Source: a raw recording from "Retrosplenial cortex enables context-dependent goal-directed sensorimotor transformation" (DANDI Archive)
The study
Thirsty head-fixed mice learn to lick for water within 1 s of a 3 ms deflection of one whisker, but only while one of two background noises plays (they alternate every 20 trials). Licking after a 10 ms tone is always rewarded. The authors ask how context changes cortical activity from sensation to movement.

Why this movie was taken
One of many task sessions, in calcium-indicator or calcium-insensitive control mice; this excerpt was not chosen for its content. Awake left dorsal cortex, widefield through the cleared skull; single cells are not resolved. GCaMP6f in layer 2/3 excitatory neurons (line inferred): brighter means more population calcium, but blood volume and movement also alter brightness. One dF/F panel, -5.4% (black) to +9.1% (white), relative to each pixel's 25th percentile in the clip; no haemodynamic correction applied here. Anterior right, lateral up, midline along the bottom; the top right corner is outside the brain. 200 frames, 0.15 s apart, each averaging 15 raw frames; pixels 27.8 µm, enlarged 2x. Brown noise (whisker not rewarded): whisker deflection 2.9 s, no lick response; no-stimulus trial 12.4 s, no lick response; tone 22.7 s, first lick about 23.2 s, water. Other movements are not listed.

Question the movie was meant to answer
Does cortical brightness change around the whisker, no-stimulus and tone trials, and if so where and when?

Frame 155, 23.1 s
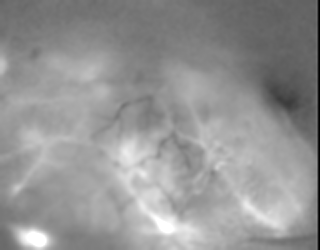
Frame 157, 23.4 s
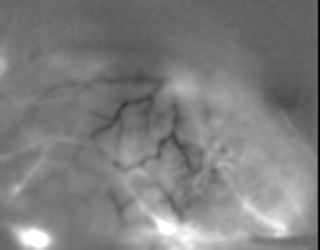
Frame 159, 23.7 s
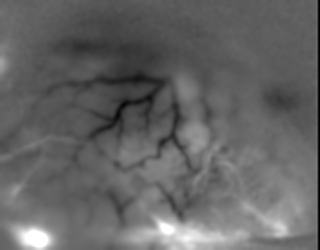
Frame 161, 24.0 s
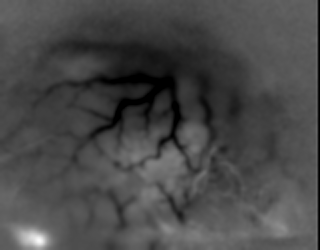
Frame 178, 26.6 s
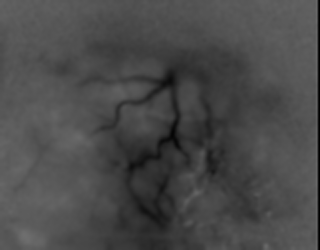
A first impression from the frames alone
The deepest blood-like darkening is not where the bout was brightest, and medial cortex darkens last. Seen: medial sensorimotor tissue reaches the display ceiling at 22.4 s. The deepest darkening, at 24.6 s, lies over the lateral trunk and anterolateral cortex, while tissue between the medial vessels is then among the brightest. Medial tissue darkens clearly only by 26.4-27.2 s, with a medial vessel loop that was not dark at 24.0 s, as lateral cortex recovers. Established: pial dilation can travel upstream beyond active tissue, and haemoglobin reduces fluorescence. Inference: the lateral phase could combine upstream dilation with a licking-related response, and the medial phase could be a slower supply or drainage compartment, or a later limb movement. Residual medial calcium could also hide early local hyperaemia. The notes report both phases but do not treat the spatial mismatch and the late vessel set as one problem.

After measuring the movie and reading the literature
Brightest cortex darkened later after a licking bout
After one large movement-and-licking bout, the strongest blood-like darkening lay beside the cortex that had been brightest, which reached its own dip almost two seconds later; a delay this long appeared in only one of eight bouts, and leftover calcium signal hiding an ordinary blood response is the likeliest, but untested, cause.

What cannot be tested comes first. The movie has one wavelength and no lick or limb trace after the first lick, so calcium and blood cannot be separated and no cause is shown. The full pattern is also rare: strong mismatch with a delay above one second appears in 1 of 8 GCaMP bouts.

What is seen. Around a tone and a lick, medial sensorimotor cortex brightened most, then a branching set of vessels darkened, as extra blood would do. Brightest and darkest pixels hardly overlap (0.01 at the 10% threshold), and the brightest pixels reach their minimum a median 1.80 s later. Lateral clipping makes that figure approximate. Among hot medial pixels between vessels, 96% reach their minimum at or after 26.1 s.

Two details change the meaning. Many medial vessels are dark early, deepest at 24.75 s, with paler tissue between them. Medial tissue also fell as far from its own peak as lateral tissue, about 11 points. It started higher.

The likeliest reading, at about 50%, is that calcium persisting in medial cortex offset the blood signal until activity ended. In 73% of hot medial pixels the largest late fall begins at 25.95 s, while anterolateral cortex recovers and a bright edge spot vanishes. Medial frame-to-frame changes follow that spot better than all 25 time shifts (r 0.55). But posterior cortex (0.58) and the area outside the brain (0.40) also do, so the spot may partly be an optical sign; the 25.95 s step itself is absent outside the brain. Detrended correlations are uneven.

The late loop is a separate matter. It declines slowly, with only a small step, is continuous with the trunk at 19.8 s, and follows it by about 0.6 s outside the bout. A slower distal branch fits it better than unmasking; a vein is not excluded.

Other bouts mostly argue against a rule. The main movie's earlier bout, RD057 and RD049 overlap above chance with delays of 0-0.15 s. RD042 shows low overlap at 5-10% only, with delays of 0.30 and 0.60 s. In the GFP mouse 2 of 3 bouts show low overlap but none a positive delay, and its bright pixels are partly an edge spot.

The passages read in the source paper do not report this and describe no haemodynamic correction. The nearest opened paper, PMC12119086, already shows regionally uneven, vessel-related GFP signals during behaviour. What remains is one described bout of a known confound. The clip-based baseline, display clipping and single wavelength could all contribute to the apparent mismatch.

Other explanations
(a) Slower distal branch of the same, probably arterial, tree: about 22% as main cause, and the better account of the loop itself. For: at 19.8 s the loop is bright and continuous with the trunk; outside the bout it follows the trunk with r 0.50 at 0.60 s lag against 0.08 at zero lag; early medial vessels have zero lag, r 0.56. Against: one movie; vessel type unknown; does not explain the abrupt tissue fall.
(b) Venous drainage compartment: about 8%. For: the lag. Against: continuity with the trunk; PMC5003860 expects veins to dilate little.
(c) A second movement near 26 s with its own medial blood response: about 8%. For: abrupt change then. Against: no new medial brightening precedes it. Untested: no limb trace.
(d) Displacement, focus or stray light: about 8%. For: spot-linked fluctuation reaches outside the brain, and the anteromedial window could not be registered. Against: small measured shifts; no step outside the brain at 25.95-26.25 s.
(e) True mismatch of blood supply and activity, including licking-driven lateral flow: about 4%. For: low overlap in 3 of 8 GCaMP and 2 of 3 GFP bouts at 10%. Against: most GCaMP bouts overlap above chance, and GCaMP brightness is not a pure activity map.

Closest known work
Nearest opened: PMC12119086 (opened by passages). GFP signals at locomotion onset are strong across dorsal cortex, vary by region, relate to vessel dilation and do not simply follow local activity. Same: blood-driven fluorescence patterns during behaviour that need not match activity. Left as new: only the description of one licking bout with a 1.80 s bright-to-dark delay and a late medial loop, in 1 of 8 bouts; no new mechanism.
PMC5003860 (opened by passages): haemoglobin absorption contaminates GCaMP multiplicatively, and a caption says the uncorrected map 1.7 s into a whisker stimulus is dominated by negative haemodynamic contrast. Same mechanism and sign; it measures haemoglobin, this movie does not.
PMC11931294 (opened by passages): arteries, pial veins and draining veins differ in timing during locomotion; there the remote change is an early HbT decrease in draining veins, not late darkening.
PMC10592480 (opened by passages): joint neural and haemodynamic mapping; context only.
PMC7481125 (not opened, abstract only): retrograde dilation of pial arteries in awake mice.
PMC4922613 (not opened, abstract only): local and global haemodynamic components.

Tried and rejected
General sequence: rejected; a delay above 1 s occurs in 1 of 8 GCaMP bouts. Threshold artefact: rejected for the target (5-30%), but not for RD042, which is near chance at 20-30%. Whole-brain displacement: unlikely where measurable, anteromedial window unresolved. Edge spot as a clean movement clock: rejected, it co-varies with signal outside the brain, and in the GFP movie it saturates and fluctuates. Late loop as an isolated vessel: rejected, continuous with the trunk at 19.8 s.
Could processing have produced it? The baseline is each pixel's 25th percentile within this clip, so "below baseline" depends on that excerpt; medial pixels that are often active could have a different zero. This could change the depth mismatch but not the time of each pixel's minimum. Display clipping hides the true depth and blurs the timing of lateral minima (trunk at the floor from 24.15 to about 26 s), so the 1.80 s delay is approximate. Averaging 15 raw frames gives 0.15 s resolution and cannot create a delay of over 1 s. One plane combines calcium and blood, which could produce the apparent mismatch. Bout windows were chosen by eye, and the excerpt holds one such large bout.

